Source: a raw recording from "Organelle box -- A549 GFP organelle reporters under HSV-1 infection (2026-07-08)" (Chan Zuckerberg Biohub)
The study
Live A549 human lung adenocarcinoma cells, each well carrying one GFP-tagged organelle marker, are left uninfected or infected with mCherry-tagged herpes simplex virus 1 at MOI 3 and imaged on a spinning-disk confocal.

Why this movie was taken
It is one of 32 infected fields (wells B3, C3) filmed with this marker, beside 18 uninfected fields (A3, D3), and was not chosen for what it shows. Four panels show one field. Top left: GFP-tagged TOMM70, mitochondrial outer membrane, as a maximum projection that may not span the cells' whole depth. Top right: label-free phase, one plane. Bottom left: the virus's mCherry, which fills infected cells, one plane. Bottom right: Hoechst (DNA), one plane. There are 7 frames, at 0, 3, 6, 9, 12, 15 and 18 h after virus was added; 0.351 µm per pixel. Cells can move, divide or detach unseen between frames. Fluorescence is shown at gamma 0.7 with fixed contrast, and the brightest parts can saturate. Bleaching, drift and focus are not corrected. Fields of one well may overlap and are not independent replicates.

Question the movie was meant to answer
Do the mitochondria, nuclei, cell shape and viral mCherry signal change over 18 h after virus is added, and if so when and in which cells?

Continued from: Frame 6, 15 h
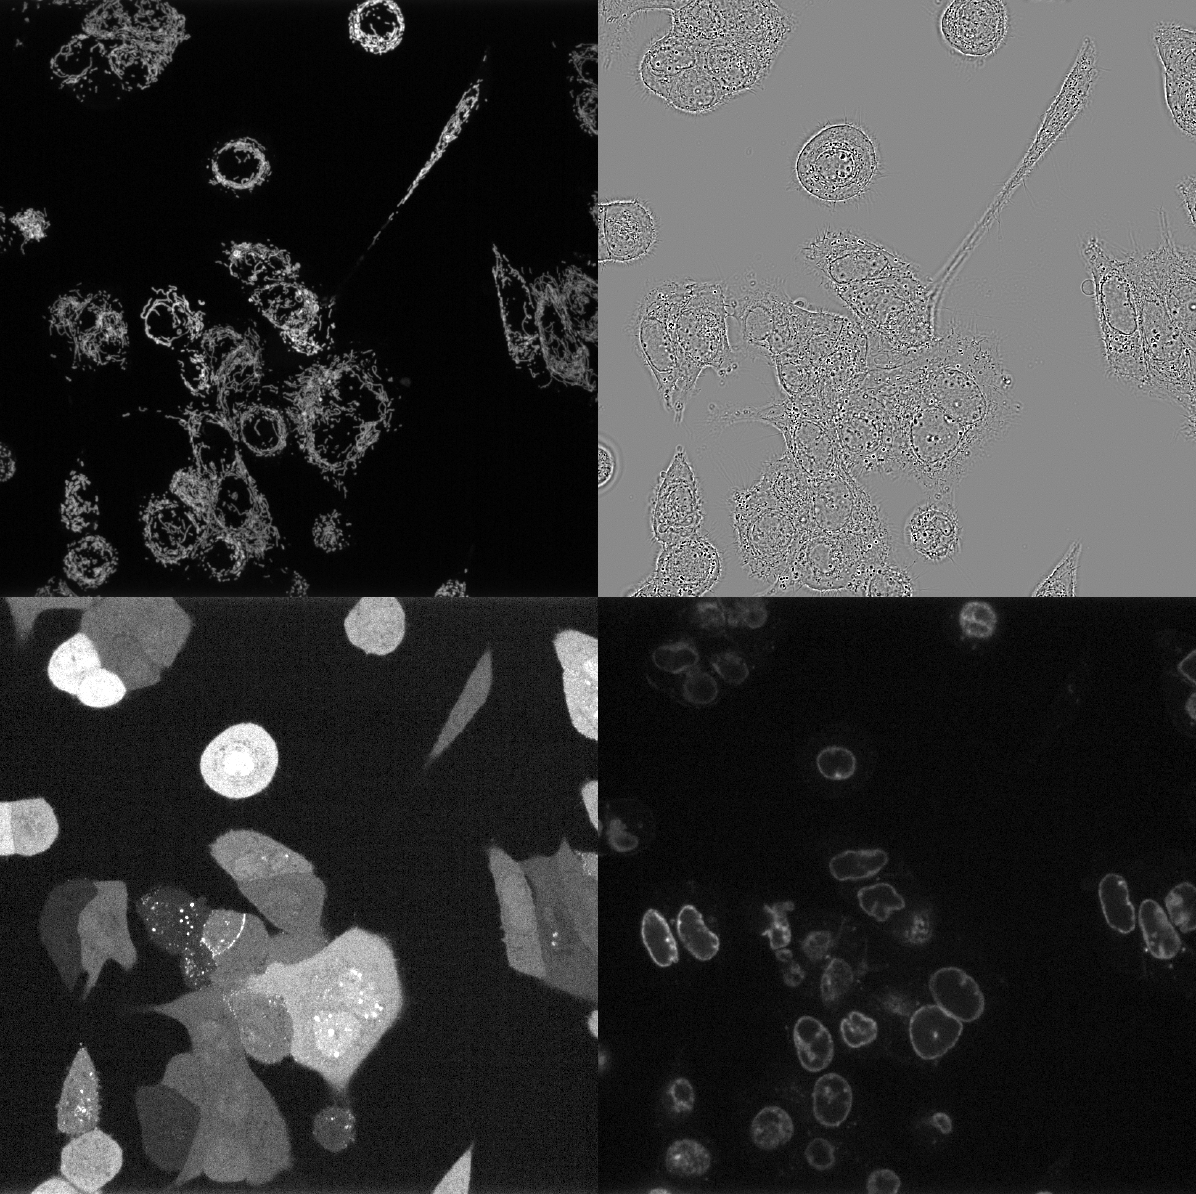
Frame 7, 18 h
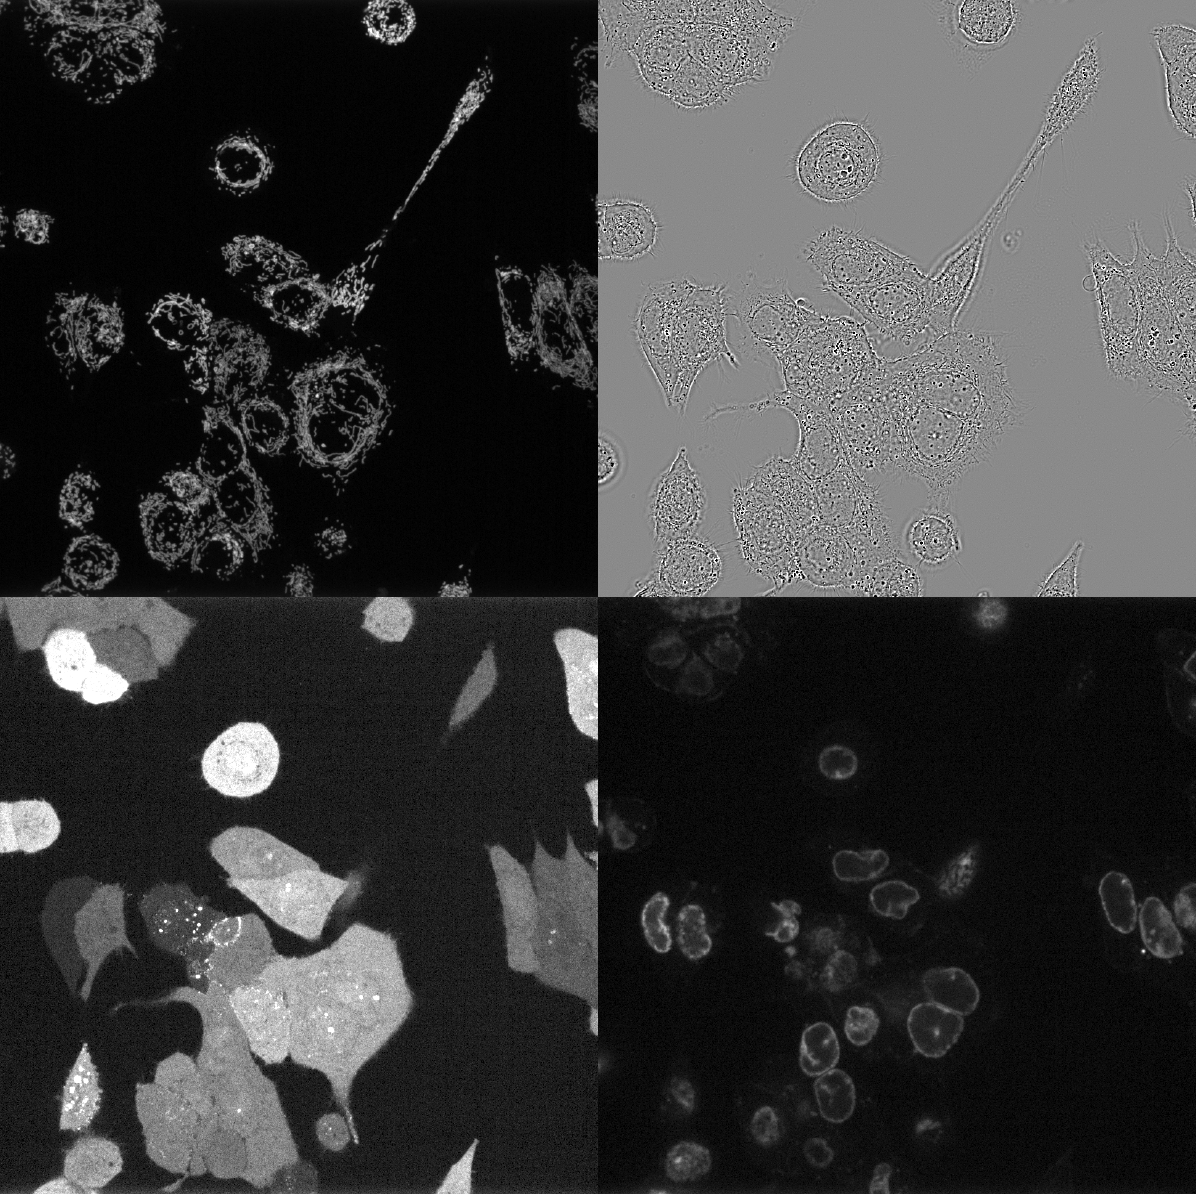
Viral expression is evening out across the island as slower cells catch up. The small cell beside the binucleate area, dim at 15 h, now nearly matches it in mCherry, and the lower upper-island cell and the dark lower-left cell have risen too. Their separate brightness jumps suggest cells on different infection schedules. Foci become larger and brighter in the lower-left spindle cell but fewer in the binucleate area, through dispersal, export or a focus change. The junctional arc has contracted into a small ring.

Cells are now pulling in more: the right-hand group and left-hand pair draw back between anchored points, the top cell shrinks further, and the tapering island cell is left with a thin curved tail. That cell's nucleus now touches the nucleus below it inside evenly filled cytoplasm, a second possible fusion. The left pair's nuclei have become indented. Mitochondria remain coiled around the binucleate area's nuclei, but short pieces predominate in many other cells.

The elongated cell has moved its body and nucleus out of the island, and short mitochondria occupy its neck again, so their loss at 15 h was temporary or partly out of the imaged depth. Cells remain attached, without clear lysis.

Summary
HSV-1 delivers DNA to the nucleus, uses the host's transcription machinery, then replicates and assembles capsids there; nuclei, organelles and cell shape can all respond. In this A549 field, TOMM70-outlined mitochondria lengthened by 3 h, before any mCherry was detectable, and the island retracted and opened gaps by 6 h, while most of it was still mCherry-dark. Viral mCherry appeared faintly in a few cells at 6 h, filled most edge and isolated cells by 9 h, entered the island's interior by 12 h and reached nearly every cell by 15 h. This staggering suggests differences in dose, arrival or expression speed, possibly with spread between neighbours. From 9 h, clearly by 15 h, DNA formed thin rims around emptier interiors, probably because replication compartments displaced chromatin. Nuclear mCherry foci were fine at 9 h, then larger and fewer in the binucleate area. Mitochondria began shortening in some cells at 12 h and in many by 15–18 h, though some threads persisted. The TOMM70 tag dimmed. Single cells rounded and respread, and remaining cells showed no clear lysis at 18 h.

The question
The movie answers this largely yes, helped by uninfected fields from other wells. Viral mCherry is clearest: undetected at 0 and 3 h, faint in a few cells at 6 h, mostly in exposed and isolated cells at 9 h, and nearly everywhere by 15–18 h. Mitochondria lengthen by about a quarter at 3 h in this and two other infected fields but little in three uninfected ones, then shorten at 12–18 h, variably between cells; because uninfected mitochondria also shorten slightly by 18 h, the late length is less distinctive. TOMM70 signal per cell-covered area falls 40–44% in infected fields and 10–22% in uninfected ones, so bleaching alone is unlikely; reduced synthesis or mitochondrial loss are possible causes. Nuclei change in many cells: compare mottled chromatin at 0 h with rims at 9 and 15 h, while uninfected nuclei stay filled. Shape changes early: cell cover falls from 55% to 47% between 3 and 6 h and then holds near 46%, whereas uninfected cells spread and multiply. Individual shapes vary; the top cell rounds, respreads and rounds again. Three-hour gaps, single planes and separate wells still limit attributing every change to virus.

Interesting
First, two nuclei at the island's right, in separate mitochondrial networks at 0 h, share evenly filled cytoplasm by 9 h, touch by 12 h and have one mitochondrial ring by 15 h. A second pair in the lower island, with separate networks at 9 h, shares one mCherry level without a border from 12 h, and its nuclei touch at 18 h. This could be virus-induced fusion, or neighbours with matching expression. Confidence is moderate; membrane labelling, or mixing two differently labelled populations, with frequent imaging would test it.

Second, the left pair's dimmer cell stays far below its neighbours in mCherry through 18 h, yet its nucleus has a bright rim by 9 h and an emptier interior by 15 h. Reporter level may not track infection stage. The mismatch is clear, its cause is not; staining ICP8 and a late protein in the same cells would separate stage from reporter output.

Third, junctional puncta become a bright arc at 15 h and a small ring at 18 h. Virions may gather for cell-to-cell transfer, but membrane folding or aggregates also fit. Confidence is low; capsid, glycoprotein and junction staining or correlative electron microscopy would help.

